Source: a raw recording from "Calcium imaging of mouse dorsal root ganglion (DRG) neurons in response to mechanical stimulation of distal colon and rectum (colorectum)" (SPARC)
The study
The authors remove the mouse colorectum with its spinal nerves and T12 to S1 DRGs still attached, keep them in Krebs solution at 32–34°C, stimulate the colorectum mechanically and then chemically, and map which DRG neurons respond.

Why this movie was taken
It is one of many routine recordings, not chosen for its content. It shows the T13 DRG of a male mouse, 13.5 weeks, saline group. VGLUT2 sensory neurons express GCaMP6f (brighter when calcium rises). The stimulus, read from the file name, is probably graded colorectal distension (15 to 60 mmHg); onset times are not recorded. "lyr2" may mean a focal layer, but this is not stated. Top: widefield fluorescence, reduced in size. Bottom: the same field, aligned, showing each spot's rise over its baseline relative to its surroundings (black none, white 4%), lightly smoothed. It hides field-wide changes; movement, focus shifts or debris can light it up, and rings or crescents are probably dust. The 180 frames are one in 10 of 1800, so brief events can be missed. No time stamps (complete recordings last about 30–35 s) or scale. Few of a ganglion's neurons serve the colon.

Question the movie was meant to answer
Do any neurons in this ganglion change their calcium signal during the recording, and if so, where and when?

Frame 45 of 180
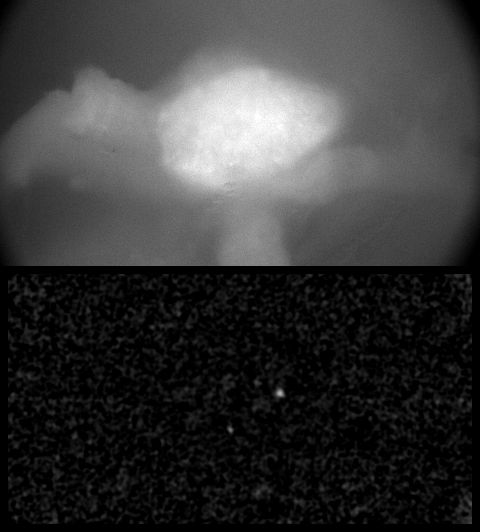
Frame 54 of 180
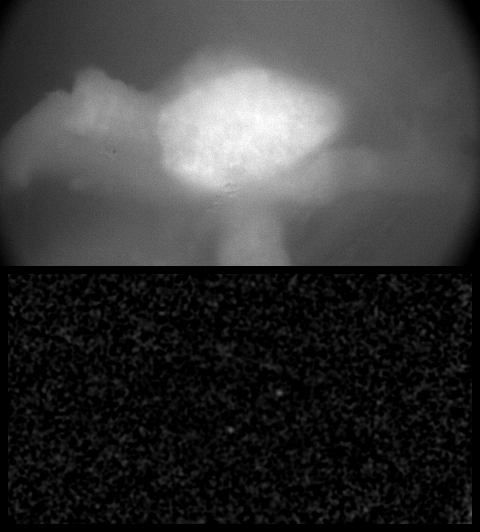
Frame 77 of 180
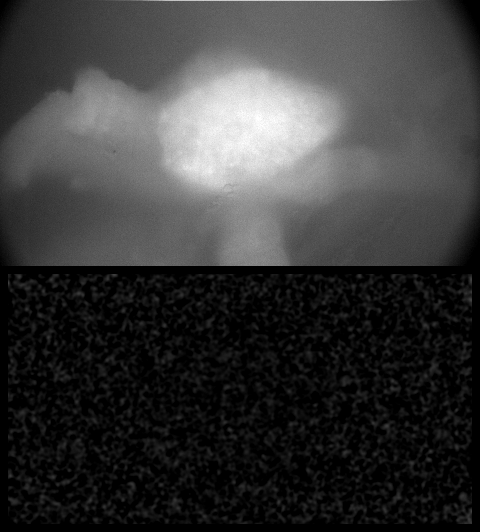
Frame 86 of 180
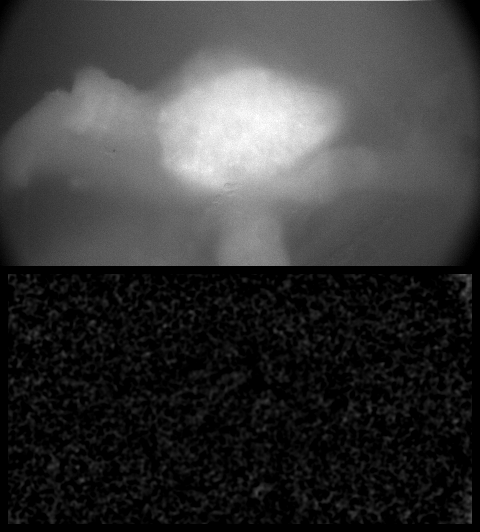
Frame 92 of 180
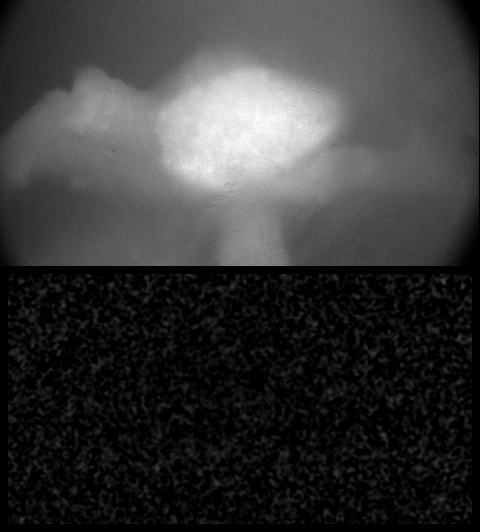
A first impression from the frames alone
Two neighbouring neurons repeatedly take turns, with the same one usually leading. Seen: the first cell rises at 31, the neighbour at 36-41, then the first again at 45-47. The first is up at 57-62 and the neighbour alone at 72. The first rises at 98-103, then falls as the neighbour climbs (103-109). Late on, the first loads (154-160) while the neighbour weakens, and reloads (176-180) as the neighbour reaches noise. The notes treat these as separate episodes; together they form a pattern lasting the whole recording. Established: DRG somata lack conventional synapses on one another, but cross-excitation and satellite-glia-mediated interactions have been described. Inference: the pair may interact in the ganglion, or be two afferents of one receptive area with different adaptation. They do overlap at 103 and 154-169, so exclusion is not strict. Subtraction of the local surround could also exaggerate opposition between neighbours.

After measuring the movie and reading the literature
Two gut nerve cells seeming to alternate
Two gut-connected sensory neurons each brighten several times during what is probably gut stretching, but their apparent turn-taking is not clearly more than chance, and a spot at one cell's site was active without the other when fluid flowed through the gut.

Sensory neurons of the colon fire when the gut wall is stretched or stroked, and their cell bodies sit scattered in the ganglion without conventional synapses on one another (established knowledge). The first reader saw two of them apparently taking turns, the same one leading.

What could not be tested comes first: pressure timing, the full frame rate, and replication, since 0 of 2 other distension movies shows both cells active. One test also goes against me: in frames 96-180 alone, B falls about 14 frames after A rises (r -0.73, p printed 0.00). It was chosen after seeing the traces and rests on one B plateau.

The signals are real in 2 of 2 cells. Without local subtraction, A brightens by about 3-5% near frames 32, 45, 59, 103 and 157 and is rising at 180; B has episodes at about 33-48 and 70-75 and a plateau at about 103-175.

The turn-taking is not supported. Both are on for 61 frames where chance predicts 52.8, and no threshold gives significantly low overlap. At frames 44-48, listed as A's return, B is still raised. B rises soon after A in 3 of 6 cases, expected 3.03. Slopes oppose only slightly (-0.11, p 0.18), and 3 of the other 44 pairs oppose more. A nominal lead in raw traces does not exceed zero lag, B is clipped there, and with B's rim pixels p is 0.06. Planted antiphase is found even at a 20% mixture, but a 20% follower only 30% of the time, so weak following could be missed.

Display shaped part of the impression. The upper image saturates over B; in the lower panel B's dip at 146-155 coincides with a spot lighting 15 px away, while rim pixels hold. Keeping one frame in ten could also hide or misorder short bursts. The bursts themselves are not made by subtraction.

In the shear movie named as the same layer, 1 of 5 opened, a spot at A's site fires while B's is silent, with matching local texture. That argues against obligatory coupling, under another stimulus.

The simplest account is two afferents with their own thresholds and adaptation. This is inference; the source defines response classes and a review describes differing adaptation. The nearest paper, PMC7991386, reports no paired timing in the text read. Ganglion GABA signalling is published but nothing here requires it, and dye coupling was absent in 3-month mice elsewhere. Nothing new is established, and the conclusion covers this pair only.

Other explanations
1. Surround subtraction or overlap creates opposition. About 80% as a contributor to B's panel dip at 146-155, which coincides with a spot 15 px away. Not the cause of A's bursts or of A falling while B rises at 103-112, which persist without local subtraction.
2. Both follow the same pressure steps or gut contractions with different adaptation, giving apparent order. About 30%, overlapping the best explanation. For: both start near 30 and 100, and B's late decline follows A's late burst. Against: A bursts at 44 and 57 without a new B rise of comparable size. Untestable without pressure timing.
3. Inhibition inside the ganglion. About 3%. For: GABA release from these cell bodies is published; late opposition in 96-180. Against: no negative association over the whole movie; in that paper GABA depolarises cell bodies and the block is placed at T-junctions.
4. Gap-junction or glial cross-excitation. About 3%. For: nominal raw lead. Against: A's site active without B in shear; 0 of 148 neurons dye-coupled in 3-month mice (this mouse was 13.5 weeks).
5. Movement or focus artefact. Under 3%: sub-pixel shifts and different time courses.

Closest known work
Nearest: PMC7991386, opened in part: same preparation and indicator, individual responses to distension and shear sorted into classes. Differs: no pairwise timing seen. Left as new: nothing established.
PMC6513768, opened in part: same group, lumbosacral ganglia, classes and positions; no interaction analysis found.
PMC5409786, passages read: GABA signalling between DRG somata, proposed inhibition of neighbouring fibres. Differs: pharmacology and stimulation, not two imaged cells alternating.
PMC10549771, passages read: parvalbumin neurons repress nociceptors in the ganglion. Differs: population loss of function.
PMC9916822, passages read: age-dependent neuron-glia dye coupling, 0 of 148 at 3 months.
PMC6288476, passages read: colonic afferent classes differ in adaptation.
PMC4549732 and PMC11024818: abstracts in search results only; cross-excitation in a nerve-injury model, and satellite glia not time-locked to neurons in naive mice.
Kim et al. on coupled activation was searched for and not found.

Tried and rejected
Aperture traces without local subtraction against annulus and panel traces; lagged correlations in four windows; slope correlations for all 45 pairs; onset-order tests with circular shifts; overlap at six thresholds; late-window lag test; lead test with B's rim pixels; planted antiphase and follower controls with power; local focus match in sister movies. Only 2 pixels near B were strictly unsaturated, so 30 nearly unsaturated ones were used. Rejected: strict exclusion, A consistently leading, an interaction required by the data. Limits: 180 of 1800 frames, so short bursts are undersampled; 8-bit clipping over B; 3-6 B onsets; no correction for many tests, which matters for the two nominal hits (raw lead, late opposition).

